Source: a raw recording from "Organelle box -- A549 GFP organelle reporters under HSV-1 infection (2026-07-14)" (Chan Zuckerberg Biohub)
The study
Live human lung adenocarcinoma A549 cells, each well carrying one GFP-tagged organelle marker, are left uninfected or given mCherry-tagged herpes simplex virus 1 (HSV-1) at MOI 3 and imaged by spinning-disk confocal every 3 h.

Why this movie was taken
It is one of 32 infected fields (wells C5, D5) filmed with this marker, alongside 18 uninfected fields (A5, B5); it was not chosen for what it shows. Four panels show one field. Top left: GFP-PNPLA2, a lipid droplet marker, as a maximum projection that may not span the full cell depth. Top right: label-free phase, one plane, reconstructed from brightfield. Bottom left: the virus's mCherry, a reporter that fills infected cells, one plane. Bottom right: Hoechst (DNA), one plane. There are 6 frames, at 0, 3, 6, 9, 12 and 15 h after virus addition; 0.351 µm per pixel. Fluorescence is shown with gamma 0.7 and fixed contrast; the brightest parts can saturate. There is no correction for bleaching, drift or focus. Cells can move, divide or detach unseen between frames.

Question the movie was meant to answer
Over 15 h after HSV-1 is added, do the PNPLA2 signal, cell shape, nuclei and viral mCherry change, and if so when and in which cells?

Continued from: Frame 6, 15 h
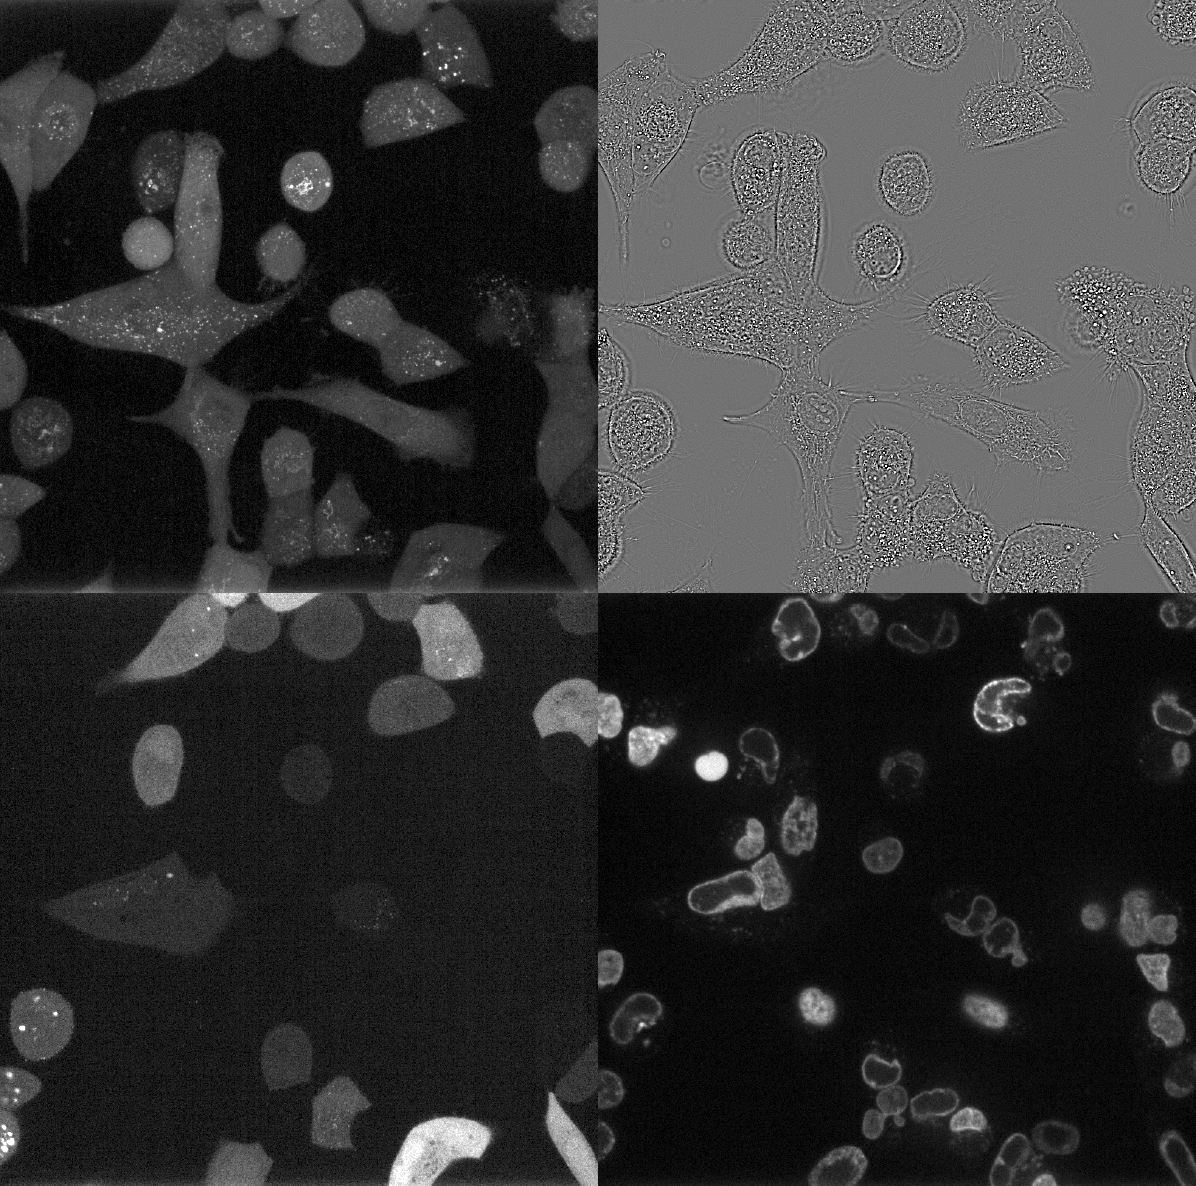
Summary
PNPLA2 frees fatty acids from lipid droplets, while HSV-1 is known to turn the nucleus into a site of viral replication. At 0 h most A549 cells were spread, with many PNPLA2 puncta and textured nuclei; a few were already stressed or dying. By 3 h, before any clear mCherry, cells were pulling apart, while uninfected cells in the same experiment were spreading. The reporter first appeared at 6 h, in four cells, and by 9 h some reporter cells had hollow nuclei with chromatin at the rim. This fits replication compartments displacing host DNA, although these were unlabelled. From 12 to 15 h the reporter brightened in most positive cells and appeared in many more, so cells ran a similar sequence after different delays. PNPLA2 clustered into chains in some cells at 12 h, which mostly became clumps or separate puncta by 15 h. Some reporter-dark cells stayed elongated with textured nuclei, and widespread lysis was not seen.

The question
Largely answered for shape, nuclei and reporter; less so for PNPLA2. mCherry is absent at 0 h, just detectable at 6 h in a few cells, stronger at 9 and 12 h, and present over about 56% of the cell area at 15 h. Chromatin moves to the rim around reporter onset, sometimes beforehand (lens-shaped cell, 9 to 12 h). Hollow nuclei rise from none to roughly 40% by 15 h; in two uninfected fields no more than two were found at any time. Cell-covered area falls from about 79 to 39%, and it also falls in two other infected fields, whereas it rises in three uninfected fields (from 52–61 to 80–86%). Retraction thus goes with infection, although cause in each reporter-dark cell is unproven.

PNPLA2 puncta per unit cell area fall by about a fifth, but uninfected fields lose as much or more, so early thinning cannot be credited to the virus. Infected fields end with fewer puncta in total, partly because their cells have shrunk; rounding and limited imaging depth may also hide some. Other work saw droplets increase about fourfold in HSV-1-infected astrocytes at 8 h (PMC8280141); no such general rise in puncta appears here, though PNPLA2 is not a direct measure of stored lipid. Well differences and 3 h gaps still limit cause and order.

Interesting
1. PNPLA2 chains may mark a brief rearrangement in infected cells. At 12 h the bottom-centre cell had chains and a notched, cleared nucleus but no evident mCherry; at 15 h it was positive and the chains were gone. A rounded cell had chains with faint mCherry, and the top-right cell a short chain with strong mCherry, so chains do not mark one fixed stage before the reporter. Dense clusters inspected in uninfected cells at 12 h looked granular rather than chain-like. Droplets may be gathering on cytoskeletal tracks or membranes. Confidence is low to moderate. Faster 3D imaging with a neutral-lipid dye and tubulin or ER labels would test this.

2. The lens-shaped cell may have fused with its neighbour between 12 and 15 h: dim mCherry and diffuse PNPLA2 signal now span a hollow and a textured nucleus at nearly even levels. Fusion could carry infection into another cell, but overlap is possible. Confidence is low to moderate. A membrane label with z-stacks, or mixing two cytoplasmic dyes, would decide.

3. One cell has been a smooth sphere since 6 h, yet stays reporter-dark with a textured nucleus at 15 h. It could be stalled in early infection, or stressed and uninfected. Confidence in the rounding is high, in its cause low. Staining for ICP4 and ICP8 plus a caspase reporter would separate these.

